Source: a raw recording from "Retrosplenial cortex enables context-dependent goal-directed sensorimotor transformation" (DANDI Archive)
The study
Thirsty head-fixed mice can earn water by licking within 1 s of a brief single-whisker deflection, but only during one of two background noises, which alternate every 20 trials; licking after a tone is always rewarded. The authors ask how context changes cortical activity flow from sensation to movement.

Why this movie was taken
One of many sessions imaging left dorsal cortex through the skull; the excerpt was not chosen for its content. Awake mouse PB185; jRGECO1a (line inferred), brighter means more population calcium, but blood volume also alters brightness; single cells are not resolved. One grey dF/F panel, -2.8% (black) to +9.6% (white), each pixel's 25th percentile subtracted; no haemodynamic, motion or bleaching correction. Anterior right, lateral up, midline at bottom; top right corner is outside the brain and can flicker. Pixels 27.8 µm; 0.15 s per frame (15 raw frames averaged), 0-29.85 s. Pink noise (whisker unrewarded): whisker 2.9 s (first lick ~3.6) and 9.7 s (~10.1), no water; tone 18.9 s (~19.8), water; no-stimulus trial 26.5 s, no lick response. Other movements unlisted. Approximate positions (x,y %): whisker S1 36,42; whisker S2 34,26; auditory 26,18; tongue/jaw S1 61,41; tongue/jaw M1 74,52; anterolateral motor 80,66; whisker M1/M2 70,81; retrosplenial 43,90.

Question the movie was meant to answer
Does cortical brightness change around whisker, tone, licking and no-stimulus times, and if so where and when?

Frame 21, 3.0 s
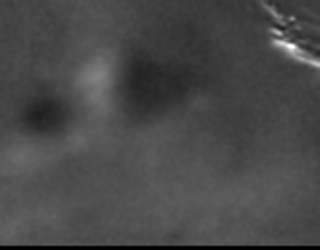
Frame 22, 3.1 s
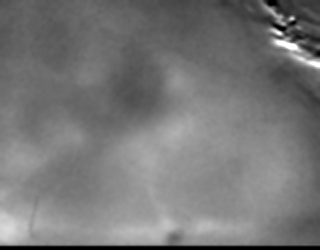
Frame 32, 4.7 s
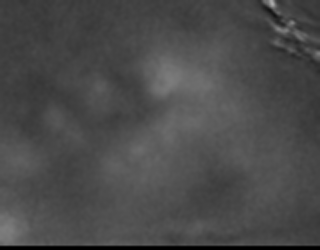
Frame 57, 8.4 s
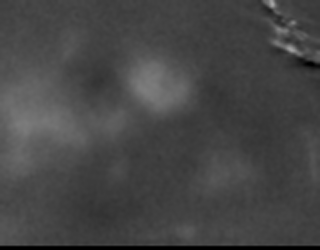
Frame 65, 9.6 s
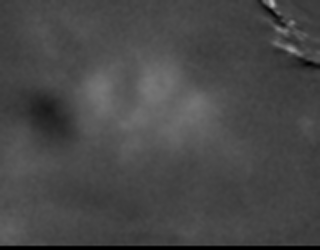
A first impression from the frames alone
A small whisker-area focus marks the start of several widespread activations, with or without a deflection. Seen: a compact focus at or near whisker S1 appears just before or within the first frames of the rises at 3.0-3.1, 9.8, 18.1 and 26.9-27.0 s. Only the first two follow a listed deflection. The 9.8 and 26.9 s foci lie at nearly the same place; 3.0 s is more lateral and 18.1 s slightly more anterior. Inference: this node may be recruited at movement or whisking onset, so part of the apparent touch response could be an onset signal. Alternatively, self-generated whisker contact mimics the stimulus. The notes treat these foci one at a time, not as a repeated onset motif.

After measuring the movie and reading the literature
Whisker-area spot follows touch, not every activation onset
A small bright spot in the mouse's whisker touch area followed most whisker flicks, but appeared clearly at only 3 of 9 widespread brain activations that had no listed trigger, so these clips do not show that it generally marks their start.

What could not be tested comes first. Whether whisking, self-contact or a spontaneous barrel event causes the untriggered foci needs whisker video and full sessions. The check on deflections without a widespread rise came out mixed.

The focus is real. In the main movie a patch at the posterior-medial rim of whisker S1 brightens more than far cortex and its surround at 4 of 4 named onsets, each in the top 5% of frames. The 9.8, 18.1 and 26.9 s increments lie within about 5 display pixels of the focus evoked by a deflection in another session of the same mouse. The 3.0 s focus lies towards S2 and the 26.9 s one is faint. The focus leads by one 150 ms frame at only 2 of 4; order inside a frame is lost to averaging.

As a general onset motif it does not hold in these clips. Across four laser-free calcium clips from three mice, the touched-whisker site is at or above the 90th percentile in 5 of 6 deflection-linked widespread onsets, 3 of 9 with no listed event and 0 of 4 after a tone. Mean percentiles are 0.94, 0.52 and 0.52; circular-shift p is below 0.001, 0.44 and 0.44. A raw ROI-minus-annulus measure gives the same counts. Of 16 unstimulated foci, 2 precede a large rise, about chance.

Some measurements go against my reading. Three of nine unlisted onsets is more than the one expected (p 0.05-0.06). Edge-flicker onsets away from stimuli show the focus in 5-6 of 25 against 2.5 expected. Of four deflections with a modest or absent widespread rise, two have a strong focus (98, 93) and two do not (64, 84), whereas the five with a large rise range from 85 to 99. So the touch response is not shown to be independent of the widespread rise, and recruitment at a subset of self-generated onsets stays open.

The likeliest account (~70%) is ordinary. At 3.0 and 9.8 s this is the C2 touch response that the source reports around Figure 3. At 18.1 and 26.9 s edge flicker suggests an unlisted movement (inference). The nearest paper opened is PMC7026117, spontaneous barrel motifs resembling evoked ones; wS1 whisking-onset activity and wS1 input to whisking initiation are in PMC10860602 and PMC5196025. What is left as new is only the possible subset link.

Artefact is unlikely: nothing comparable appears in the tdTomato clip, and static baseline subtraction cannot make a one-frame rise. Limits: few events, short excerpts, partly circular reference sites in two mice, no haemodynamic correction.

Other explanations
Probabilities for (a)-(c) are for the 18.1 and 26.9 s events, and are judgements.
(a) Whisking-onset signal in wS1 in a subset of movements, ~40%. For: flicker at those frames; whisking-onset wS1 activity is studied; slight excess, 5-6 of 25 flicker onsets. Against: 19-20 of 25 flicker onsets and 0 of 4 tone onsets reach the 90th percentile.
(b) Self-generated contact or reafference on the particle-bearing C2 whisker (Methods), ~25%. For: within ~5 px of the evoked site. Not separable without video.
(c) Spontaneous barrel event coinciding by chance, ~25%. For: 14 of 16 unstimulated foci do not precede a top-10% rise. Against: 18.1 s is at the 99th percentile, with flicker in the same frame.
Remaining ~10%: other, including artefact.
(d) The touch response is partly an onset signal (reader's main inference), ~12%. For: 9.8 s response coincides with flicker; deflections with modest or no rise are strong in only 2 of 4. Against: 3.0 s focus precedes the flicker; rec_16214005 2.9 s gives the 98th percentile with a far-cortex rise of only 0.63.
(e) Motion, vessel, haemodynamic or dark-patch edge artefact, ~5%. Against: raw rise exceeds annulus and far cortex, brief, no match in tdTomato. A different control mouse cannot exclude it for a single event.

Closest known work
PMC7026117 (opened by passages), nearest: VSD imaging of spontaneous limb and barrel motifs matched to sensory-evoked templates; says motifs starting in primary somatosensory areas evolve like sensory experience. Same: evoked-like barrel event without a stimulus. Differs: VSD, and the passages read do not tie it to movement onset or this task. Left as new: only a possible tie between a C2-site focus and some cortex-wide onsets, which is unproven here.
PMC10860602 (opened by passages): wS1 units aligned to whisking onset. Differs: units, not widefield.
PMC5196025 (opened by passages): wM1 L5 excitation precedes whisking; wS1 activity contributes to wM1 excitation and whisking initiation. Differs: no cortex-wide imaging of a wS1 focus in the passages read.
PMC8285666 (opened by passages): widefield, focal wS1/wS2 response to deflection in a whisker-lick task. Same as the 3.0 and 9.8 s foci. Differs: stimulus-aligned.
PMC13326863 (abstract opening only; not opened): brief whisking bouts and auditory cortex. Lead only.

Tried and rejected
Broad whisker-window peak: not specific, neighbouring foci enter. Main movie alone: 4 of 6 onsets at >=90th percentile, suggestive, but 2 of those follow deflections. Edge of dark patch: rejected by ROI-versus-annulus. Display: at most 2.6% of pixels white, but up to 17% black, in a frame; blacks could hide decreases, not create foci. Averaging: 15 raw frames (0.15 s) merge touch, movement and rise, so order within a frame, including the 'same frame' onsets, cannot be resolved; it would not create a local focus. Per-pixel 25th-percentile subtraction is static and cannot create frame-to-frame rises. Excerpting: 30 s per session gives few events and could by chance have picked the two unlisted foci. Laser movie not used. Withdrawn from my first version: '5 of 7 deflections' and 'second refuting condition largely met'; the latter relied on rec_16214005, which my own detector also counted as a (modest) onset. The automatic and hand-listed onset sets differ: the hand set adds, among others, rec_16214005 f26, 0.85 s after a deflection, with no focus.

